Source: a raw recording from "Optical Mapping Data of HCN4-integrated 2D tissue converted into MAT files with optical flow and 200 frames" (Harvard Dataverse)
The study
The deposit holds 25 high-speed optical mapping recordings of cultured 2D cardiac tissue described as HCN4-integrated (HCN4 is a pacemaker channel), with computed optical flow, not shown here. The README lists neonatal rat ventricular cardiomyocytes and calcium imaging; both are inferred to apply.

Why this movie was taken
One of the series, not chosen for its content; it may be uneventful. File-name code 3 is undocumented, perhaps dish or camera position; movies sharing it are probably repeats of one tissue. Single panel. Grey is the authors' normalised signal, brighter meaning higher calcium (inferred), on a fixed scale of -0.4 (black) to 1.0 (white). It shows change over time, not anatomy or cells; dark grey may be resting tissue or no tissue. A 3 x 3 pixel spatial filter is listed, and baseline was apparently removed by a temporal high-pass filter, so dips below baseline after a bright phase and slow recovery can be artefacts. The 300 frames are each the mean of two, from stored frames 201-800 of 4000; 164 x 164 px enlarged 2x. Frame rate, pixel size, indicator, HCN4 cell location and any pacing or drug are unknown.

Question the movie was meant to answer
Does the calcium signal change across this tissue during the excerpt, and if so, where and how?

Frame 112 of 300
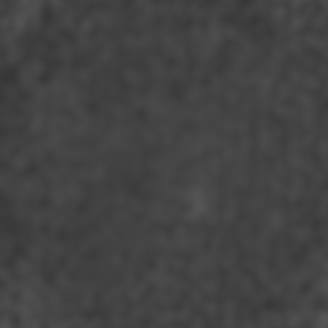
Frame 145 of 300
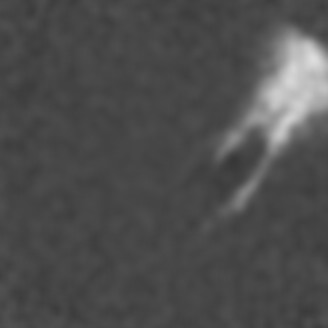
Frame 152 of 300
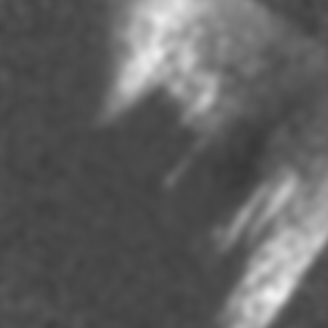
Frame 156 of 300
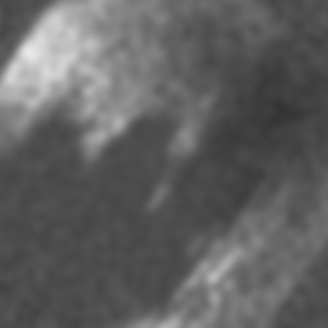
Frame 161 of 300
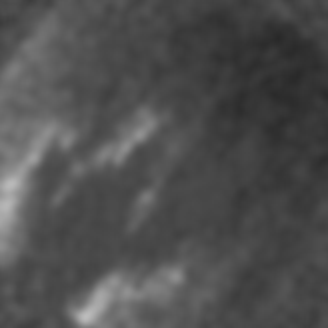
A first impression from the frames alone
A weak trail links the end of each beat to the next breakout. Seen: after each collision a faint streak and then a spot remain below the centre (86, 94; 171-172, 180; 265, 274). Activity reappears up and to the right (103-112; 197-210; 282-300) and precedes the breakouts at 145 and 233. Inference: the nearly continuous trail, with three breakouts about 88 frames apart, suits figure-of-eight re-entry whose return path holds very few excited cells. A focus at the start of the path would look almost the same. Most of the sheet looks silent while the rhythm may survive in a tiny region.

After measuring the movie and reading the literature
Faint trail links one heartbeat to the next
In a sheet of cultured heart tissue that looks silent between beats, a very weak spot of calcium activity creeps through the patch where beats start in other recordings and reaches the far side just as the next beat breaks out, so this rhythm is probably, though not provably from imaging alone, a wave circling back on itself.

The tests that would settle the mechanism, pacing, cutting the path or voltage imaging, cannot be run on this deposit. What follows separates what is seen from what is inferred.

Seen: between beats the sheet of recording 1209 looks silent, but it is not. The beats recur 88 frames apart, and for about 40 of those frames the sheet falls to near baseline. A dim spot meanwhile moves through a weakly signalling central patch: (79,108) around frame 84, (85,116) at 98, (93,105) at 104, (99,99) at 116, (104,83) at 125, then it brightens into the breakout. Located in some cycles and read in the one left out, it averages 0.036, against 0.004 with mismatched phases and at most 0.020 in 300 draws. It is present in every cycle covered, three and a partial one. The first reader's observation holds, except that the streak left by the collision is mostly fading signal, not the path.

The other three recordings are very probably the same tissue (amplitude maps correlate 0.71-0.73; rotated, at most 0.12). In 3 of 3 the patch is silent before each beat. That is a real absence: the 1209 trail added to their quiet frames is recovered at full and half strength, though barely at a quarter. Their beats start from a spot on the 1209 trail and spread both ways. At the entrance, (79,108) follows (85,116) in 11 of 11 fully covered focal beats and precedes it in 3 of 3 beats of 1209. From (85,116) to the breakout takes 9-11 frames there and 46 here.

Inferred: figure-of-eight re-entry, about 75%. The outer fronts curl round, close on the lower-left end of the patch, and a feeble impulse creeps through it.

Against it: frames 90-91 are weak. The entrance region stays above noise in 4 of 4 cycles there, but no single moving spot is resolved, and timing at (82,115) scatters by ten frames. Early signal at (79,108) lies beside the bright fronts and could be partly their residue. The focal intervals, 70-83 frames, are close to 88, so period does not decide. A focus near (84,116) with a slow one-sided exit remains at about 20%.

Could processing do this? The temporal filter acts pixel by pixel, the spatial filter is 3 x 3, and frames are averaged in pairs; none would move a spot across some 40 pixels in order, and the same processing gives no trail in the other movies. The excerpt covers few cycles, so how the rhythm began or ended is unknown.

The nearest paper read shows re-entry through a drug-impaired human sinoatrial node; slow isthmuses are textbook. What is left is one cultured patch acting as focus in three recordings and apparent return path in a fourth: a new case of a known kind.

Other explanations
1) Focus inside the patch near (82-85,115-116) at f92-98, with a slow one-sided exit: about 0.20. For: focal beats of 1220 start at (84,114-116) and those of 1216/1224 at (92-94,103-105), all on the trail; the weak link falls just before this site; its own intervals (70-83 frames) are similar; recently excited tissue at lower left would hide backward spread. Against: (79,108) is active 14-18 frames earlier in 3 of 3 beats, and the entrance disc stays above noise at f82-100 in the 3 cycles covered; in 11 of 11 focal beats spread is two-way, and where both times are measured (85,116) to (136,62) takes 9-11 frames, against 46 here. Not excluded.
2) Residual decay, scatter from bright fronts or filter rebound: about 0.03. True of the lower-left streak. It could contribute at (79,108) around f82-88, next to the fronts, which would strengthen rival 1. Against for the later path: sites rise from baseline at successive cycle-locked times, and no such trail follows the bright fronts in the 3 other recordings.
3) Noise or chosen peaks: under 0.01 (held-out cycles, partial cycle, phase-shift null).
4) Repeated or spliced frames: unlikely; noise peaks and minor timings differ between cycles.
5) External pacing at the patch: about 0.02; not excluded by metadata.

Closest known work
Nearest: PMC6981137 (passages read): optical mapping of human sinoatrial node; sodium-channel block slows intranodal conduction and gives exit block and micro- and macro-re-entry through the node. Same: pacemaker tissue as a slow re-entry path. Differs: whole human node, drug-induced, voltage. Left as new: a cultured sheet in which the patch that starts focal beats appears, in another recording, as a nearly invisible return path.
PMC4533242 (passages read): double-loop ventricular tachycardia with a central isthmus in canine infarct border zone; fronts coalesce at the entrance and re-enter. Same geometry; no pacemaker role.
PMC5119821 (passages read): simulations in which micro-re-entry inside a fibrotic maze acts as an ectopic pacemaker. Same: re-entry that looks focal from outside. Differs: simulation, circuit within the patch.
PMC5644204 (passages read): progenitor cells seeded locally in neonatal rat monolayers slow conduction and favour re-entry and faster rhythms. Same kind of culture; electrode data, no dim path in the passages read.
PMC6337610 (passages read): HCN4-expressing progenitor cells as biological pacemaker; no re-entry through the pacemaker in the passages read.
PMC6864514 (abstract opening only): TBX18 pacemaker nodes and source-sink mismatch.

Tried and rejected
Whole-frame peak tracking during the collision (about f61-91) follows the bright fronts or their residue, so a restricted window was used for the entrance. Steepest-rise times are unreliable at these amplitudes (e.g. (103,97) gave f96 although its trace peaks near f119; (75,112) in one beat of a check gave f114), so peak times and held-out spots were used. Fixed-offset alignment of 1224 and 1220 failed before their next beats because intervals vary; backward alignment fixed this. The first beat of 1220 was left out of the order count because the movie starts inside it. At quarter strength the added trail is barely separable from none (0.007-0.008 against 0.003-0.004), so a much fainter trail in the other recordings cannot be excluded. Sheet speed is a rough median. No paper for the deposit was found.

